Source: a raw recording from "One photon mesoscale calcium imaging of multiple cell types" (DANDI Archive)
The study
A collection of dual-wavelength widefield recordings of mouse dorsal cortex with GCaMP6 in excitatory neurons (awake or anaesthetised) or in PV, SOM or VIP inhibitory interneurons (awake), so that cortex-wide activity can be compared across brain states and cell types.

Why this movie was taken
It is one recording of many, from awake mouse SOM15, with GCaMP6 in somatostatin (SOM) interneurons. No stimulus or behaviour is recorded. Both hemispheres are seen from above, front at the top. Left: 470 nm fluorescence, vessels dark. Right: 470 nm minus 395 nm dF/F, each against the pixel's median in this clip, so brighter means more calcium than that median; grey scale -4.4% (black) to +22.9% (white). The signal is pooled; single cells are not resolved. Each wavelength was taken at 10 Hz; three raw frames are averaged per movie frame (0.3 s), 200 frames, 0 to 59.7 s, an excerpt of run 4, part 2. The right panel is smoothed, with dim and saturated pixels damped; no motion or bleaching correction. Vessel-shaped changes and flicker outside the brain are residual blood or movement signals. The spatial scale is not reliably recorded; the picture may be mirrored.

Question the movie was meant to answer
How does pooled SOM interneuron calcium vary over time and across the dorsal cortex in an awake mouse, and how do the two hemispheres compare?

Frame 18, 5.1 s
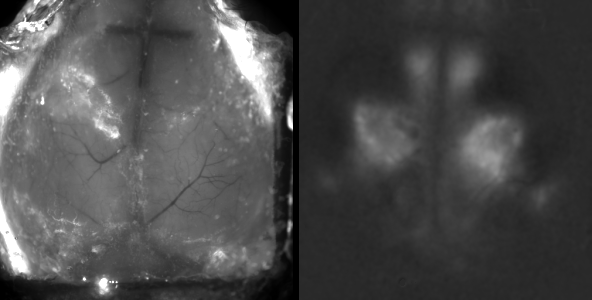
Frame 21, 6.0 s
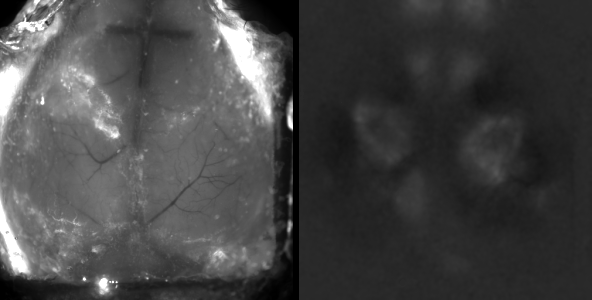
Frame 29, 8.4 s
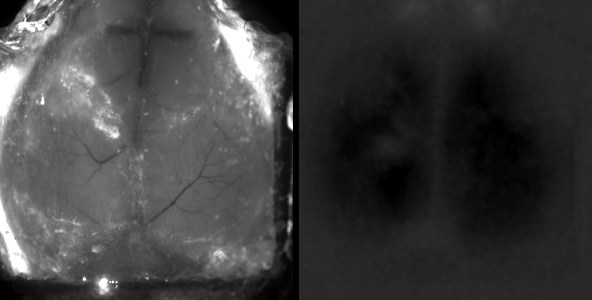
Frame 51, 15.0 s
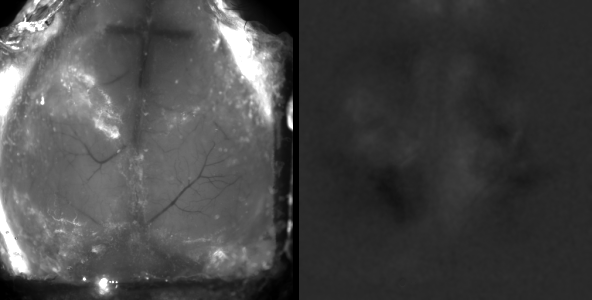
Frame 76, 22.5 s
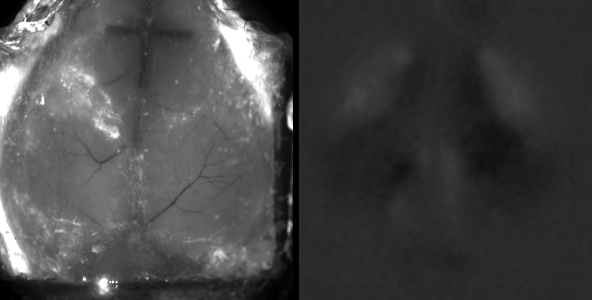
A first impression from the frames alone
Offset rings follow the outline of the preceding patch rather than one fixed contour. Seen: both cores hollow out as they switch off at 6.0 s and again at 37.5 to 38.1 s. The rings differ: at 6.0 s they are larger and reach further forward, like the broad patches at 5.1 s, whereas at 37.5 s they are smaller and oval, like the patches at 36.9 s. Inference: a fixed anatomical rim, expression pattern or baseline error should keep one outline, so a ring that scales with the patch favours a dynamic cause. Drive may end first at the centre, or SOM cells at the edge may keep being excited by horizontal pyramidal axons. In visual cortex, SOM cells are known to be recruited by horizontal input. The notes find the reference about equal in centre and margin at both times. Faster buffering or clearance of calcium at the most active centre remains possible.

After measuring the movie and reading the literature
Fading patches leave rings of unsettled cause
As paired patches of inhibitory-cell signal fade in one mouse's cortex they briefly look hollow, and on the left the ring clearly follows the patch that came before it, but the choice of baseline, a shifting patch and a faster-fading centre cannot be told apart from this one-minute clip.

The decisive tests, unsmoothed raw data across a whole run and imaging of single SOM cells with behaviour, cannot be done here. The test of repetition failed its own control: an automatic survey found 0 of 9 hollows in this movie, where rings are visible, so its counts elsewhere establish neither repetition nor absence.

What is seen is simple. In one mouse, two fades on two sides give four patch-fades. All look hollow or arc-like; three contain a closed hollow of 0.21-0.73% inside the patch with the supplied baseline. The first patches are larger than the second (left 2710 vs 1308 px, right 2467 vs 1509 px). The ring clearly follows its own patch in the two left fades; the right side is an arc in one event and does not discriminate in the other. The observation is therefore partly confirmed.

The reader inferred a dynamic cause because a baseline error should keep one contour. That argument is not safe: a uniformly fading patch on an uneven fixed floor reproduced the left event 1 ring at the right place (0.54% of 0.73%). But it did so in only 1 of 4, and only from late starting frames, so I withdraw my first claim that the rings are mostly a baseline effect. A low-percentile baseline strongly shrinks 1 of 3 closed hollows, barely changes one and deepens one. Another quiet baseline, frames 27-33, deepens both left hollows.

Does the centre fade first? The centre-to-edge ratio of signal remaining is compatible with uniform fading in 3 of 4. In right event 1 it is 0.75-0.94 with intervals below 1, although one late-start, higher-floor test includes 1. That is the best evidence for the reader's idea, and it is one patch. Late recruitment and shift also occur: the broad outline is present at frames 115-117 before the patch shrinks, and right event 2 moves forward. The reference is equal only in event 2; in left event 1 it has its own hollow beside the ring.

Could processing make it? The 60 s excerpt sets the median baseline and can shape ring depth. Three-frame averaging and smoothing are linear and cannot by themselves hollow a stationary patch, but can blur a moving one. Reference subtraction is not the sole source: left rings are present in 470 nm alone. Display saturation affects the right peaks.

The record reports no rings; no parent paper was found. The nearest biology I opened is Martinotti-cell lateral inhibition in slices. I infer a mixture of baseline and changing patches, about 50%; centre-first fading is about 20% as a cause and remains unrepeated.

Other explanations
1. Centre fades first, or edge is sustained. For: right event 1 centre/edge fraction is 0.75 [0.66-0.85] from frame 14, 0.88 [0.83-0.93] from 16 and 0.94 [0.90-0.98] from 18 (5th-percentile floor); display saturation at the right peak would hide, not create, this. Left event 2 hollow survives low floors (0.32-0.46%). Against: 3 of 4 intervals include 1, and right event 1 from frame 18 includes 1 with a 20th-percentile floor (0.97 [0.93-1.02]). About 20%. Horizontal pyramidal drive cannot be tested here.
2. Patch shift or late recruitment alone. For: frames 115-117 have event 1's broad beaded outline (IoU 0.75-0.88) before the patch contracts; right event 2 residual is front-bright, back-dark. Against: does not by itself explain the small closed left event 2 hollow. About 15% alone.
3. Baseline alone: 1 of 4 reproduced; about 8%.
4. Residual blood signal: left event 1 has a 395 nm hollow (x71,y126) beside the calcium hollow (x75,y125), and doubling the reference reverses its contrast (+0.20 to -0.78, own baseline); right event 1 only falls (+1.00 to +0.49), event 2 reference is nearly flat. The scale factor could not be fixed (0.60 to 5.3, r 0.34). About 5% alone.
5. Faster calcium clearance at high amplitude: not excluded for right event 1, not seen in 3 of 4; about 2%. Motion: below 1%.

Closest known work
PMC6173769 (passages opened) is nearest in biology: delayed lateral inhibition through Martinotti cells in slices; same cell class, no cortex map and no fade ring. PMC6462485 (passages opened): PV and SST activity ahead of an ictal core in slices; resembles a rim, but during seizure spread. PMC12119086 (passages opened) is nearest for the confound: GFP-only imaging with blood-related changes of about 1% that vary over cortex; no fade rings, no SOM comparison. PMC13485306: abstract only. What is left as new is only the description of a fading SOM patch with a ring that follows that patch, clear on the left side of one mouse; ring searches returned no match, which is a limited search.

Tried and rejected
My first submission said the rings were mostly a baseline effect, at 70%; stricter within-patch tests gave 1 of 4, so that claim is withdrawn. Lowest-pixel hollow picking was biased toward low values and patch edges. The wider-window hole measure also caught a vessel feature near x116,y134 and gaps outside the outline. The uniform-decay model fits right event 2 poorly (variance explained -0.57 from frame 122, 0.29 from 124). Fraction profiles detect a synthetic 20% centre loss. The automatic survey missed known rings and had poor synthetic recovery (3/9, 13/25, 11/23, 15/20, 16/24); its centre/edge medians (SOM15 0.97, SOM14 1.00, SOM09 0.89, SLC09 0.70, SLC11 0.76) may reflect selection of patches at their peak and moving activity, so they are not used as evidence for centre-first fading. SOM09 frames 44-45 hollows (0.27-0.47%) fell to about 0.12%; no clear ring by eye in displayed SOM14 or SLC09 fades. Hollow shapes at frames 180-198, some during rise, were not modelled. Not possible here: unsmoothed raw data, rest of the run, behaviour, two-photon imaging.

